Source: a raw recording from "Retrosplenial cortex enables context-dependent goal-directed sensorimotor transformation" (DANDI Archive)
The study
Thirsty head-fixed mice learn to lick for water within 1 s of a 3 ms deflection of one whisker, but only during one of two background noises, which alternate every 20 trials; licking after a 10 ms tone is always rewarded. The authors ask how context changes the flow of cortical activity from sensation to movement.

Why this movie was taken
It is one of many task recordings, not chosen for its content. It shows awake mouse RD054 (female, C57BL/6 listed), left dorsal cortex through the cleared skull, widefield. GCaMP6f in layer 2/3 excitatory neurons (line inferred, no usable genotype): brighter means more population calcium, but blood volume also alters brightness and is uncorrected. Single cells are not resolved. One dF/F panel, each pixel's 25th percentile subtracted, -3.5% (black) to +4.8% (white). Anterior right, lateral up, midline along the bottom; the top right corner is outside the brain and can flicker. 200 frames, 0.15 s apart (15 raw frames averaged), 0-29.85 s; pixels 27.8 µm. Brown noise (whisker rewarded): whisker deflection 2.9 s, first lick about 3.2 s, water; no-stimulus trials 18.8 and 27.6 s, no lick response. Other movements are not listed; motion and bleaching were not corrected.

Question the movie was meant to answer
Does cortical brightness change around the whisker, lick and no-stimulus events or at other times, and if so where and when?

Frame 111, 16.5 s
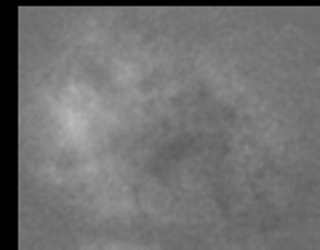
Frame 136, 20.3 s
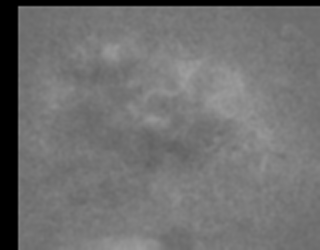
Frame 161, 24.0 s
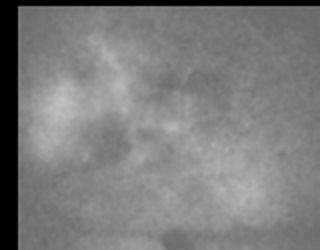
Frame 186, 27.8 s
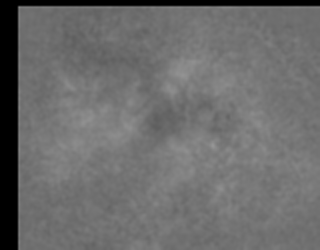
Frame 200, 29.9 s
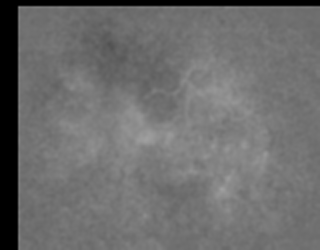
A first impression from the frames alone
A repeated sequence: posterior dimness, posterior burst, then a midline-parallel band. Seen: posterior cortex is dim at 20.4 s, bursts at 20.6-20.7 s, and a band along the midline follows at 21.0-21.3 s. About 8 s later the order recurs: dim at 28.4 s, burst at 28.5 s, medial band at 28.8-29.1 s with lateral and posterior cortex dark. The brain border does not shift. Established: widefield studies report recurring spontaneous motifs and opposed medial and lateral networks. Inference: a shared low-activity state may end in posterior cortex and hand over to retrosplenial-cingulate-motor circuits. Two examples could be chance, and a medial vein or sinus signal could contribute to the band.

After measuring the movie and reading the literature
Back-then-midline brightening seen twice, no proven sequence
In quiet moments of one recording of an awake mouse, the back of the cortex twice went dim, flashed, and was followed by a bright band near the midline, but the other flashes counted (4 in this clip, 24 in four other clips) do not show that one reliably leads to the other.

The tests that matter first. A hand-over needs posterior upstrokes averaged over a full session with face and pupil video; that could not be run. The shorter versions that could be run came out against it.

What is seen: in mouse RD054, while it was not licking, posterior cortex dims at 20.40 s and 28.35 s, rises by about 2% within one or two frames, and a strip parallel to the midline is brightest at 21.15 s and 28.8-29.1 s. This holds for 2 of 2 stated episodes. The head did not visibly shift: the off-brain corner and skull-edge pattern stay flat, while the edge index reaches 1.26 elsewhere. The strip is brightest away from the midline vessel. The posterior step (2.09% in a frame) exceeds anything in the posterior box of one GFP movie (0.76%), so it is probably calcium; blood was not corrected, and arteries are bright in episode 2.

The episodes differ. Dim and band maps agree (r 0.81, 0.68), burst maps only weakly (0.44), and posterior-lateral patches are bright with the first band and dark with the second. About 52% and 71% of the medial rise occurs while posterior cortex is still bright.

Does posterior cortex lead? The two signals match best at zero lag, for 15 of 15 box positions. Four held-out upstrokes were followed by medial changes of 0.05-0.26% (p 0.24). In four other GCaMP clips, away from stimuli and licks, the raw medial signal rose after 19 of 24 upstrokes, but gained on the brain-wide mean after only 9 of 24, so the rise is shared across cortex. None of five other movies holds a clear copy.

Evidence the other way: episode 2 is the best match to episode 1 in the clip, and with both discovery episodes kept the raw medial rise reaches p 0.027. Scrambled recordings equal the stated pair in 48% of runs and the clip's best pair, the same episodes one frame earlier, in 16%. That test is weak: two rewarded licks in another mouse gave p 0.08. A rare motif in this mouse is not excluded.

Cause is untested: body or eye movement and arousal were not measured here. Averaging cannot make the order; choosing two episodes from a 30 s excerpt can make it look like a rule.

The passages read in the source paper show zero-lag correlations, not this sequence. Recurring spontaneous waves, including visual-to-motor ones, are known (PMC5401891), as are strong resting fluctuations (PMC10592480). This is most likely ordinary spontaneous activity.

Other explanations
1. A real recurring posterior-to-medial motif, too rare here to prove: about 10%. For: same order in 2 of 2 episodes, best match in the clip. Against: zero-lag symmetry, 4 held-out upstrokes with little medial rise, 9 of 24 elsewhere; in the same mouse's second clip the asymmetry is the other way (medial first, -0.37, null -0.34 to 0.35).
2. Unlisted body, eye or arousal change driving both regions: about 8%. Not testable: no face, eye or pupil data. Skull edge is flat, which excludes only a brain shift.
3. Blood, sinus or motion as the whole pattern: about 2%; a slow share of the band from blood is more likely. For: arteries are bright in frames 189-199; GFP medial signal can jump 1.61% in one frame. Against: flat edge, band off the midline, slower GFP posterior changes (one GFP movie, another mouse).
4. Low-activity state as the cause of a hand-over to retrosplenial-cingulate-motor circuits: untested; nothing was manipulated.

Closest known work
Nearest opened: PMC5401891 (passages; Shimaoka 2017). Same: spontaneous large-scale wave motifs recurring in mouse dorsal cortex, including visual (with secondary motor) to primary motor, more frequent towards waking, and somatosensory to visual and retrosplenial. Differs: voltage, sedation to waking, k-means clusters from 6 mice, no dim-burst-midline-band order. What would be left as new is only that order in an awake mouse, and it is not established here.
PMC10592480 (passages): awake widefield calcium with strong spontaneous fluctuations and anterior-posterior decorrelation at rest; no such sequence.
PMC12894671 (passages): awake visual 5-Hz bouts with retrosplenial co-oscillation, lag about 18 ms; far faster.
PMC7096182 (passages): medial and visual subnetworks around ripples, medial-to-lateral order, opposite to the claim.
PMC10015011 (passages): voltage waves from anaesthesia to wake; anaesthetised waves mainly fronto-lateral to parietal-medial.
PMC11116703 (passages): retrosplenial components least prominent awake; components mostly confined to the midline discarded as possible blood or movement signal.
PMC8186564 (abstract only, a check, not opened): visual transient then sustained motor recruitment in a visual task.

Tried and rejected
Skull shift, off-brain flicker, repeated frames: no sign. Midline sinus as the whole band: peak is off the midline. Fixed posterior-to-medial lag: not found, before or after regressing out the brain-wide signal. A 1-2 Hz rhythm: spectral peak at 0.31 Hz, though 40% of posterior power is above 0.8 Hz. Medial band preceded by a top-10% posterior rise: 3 of 6 peaks against 0.31 by chance.
Correction: I first wrote that medial rises in other movies mostly fall on licks. A check shows they persist away from stimuli and licks (19 of 24) but not relative to the brain mean (9 of 24). In a check the printed main-clip 'heldout' p (0.27) still contains episode 2 through an indexing slip; the four true held-out values are -0.14, 0.13, 0.04, 0.12.
Processing: 15-frame averaging hides lags under 0.15 s but cannot make an order over 0.3-0.75 s; the 25th-percentile subtraction is one constant per pixel. Widefield mixes depth and scattered light, so area borders of the band are approximate. Picking frames from a 30 s excerpt is the step that could create an apparent repeat.

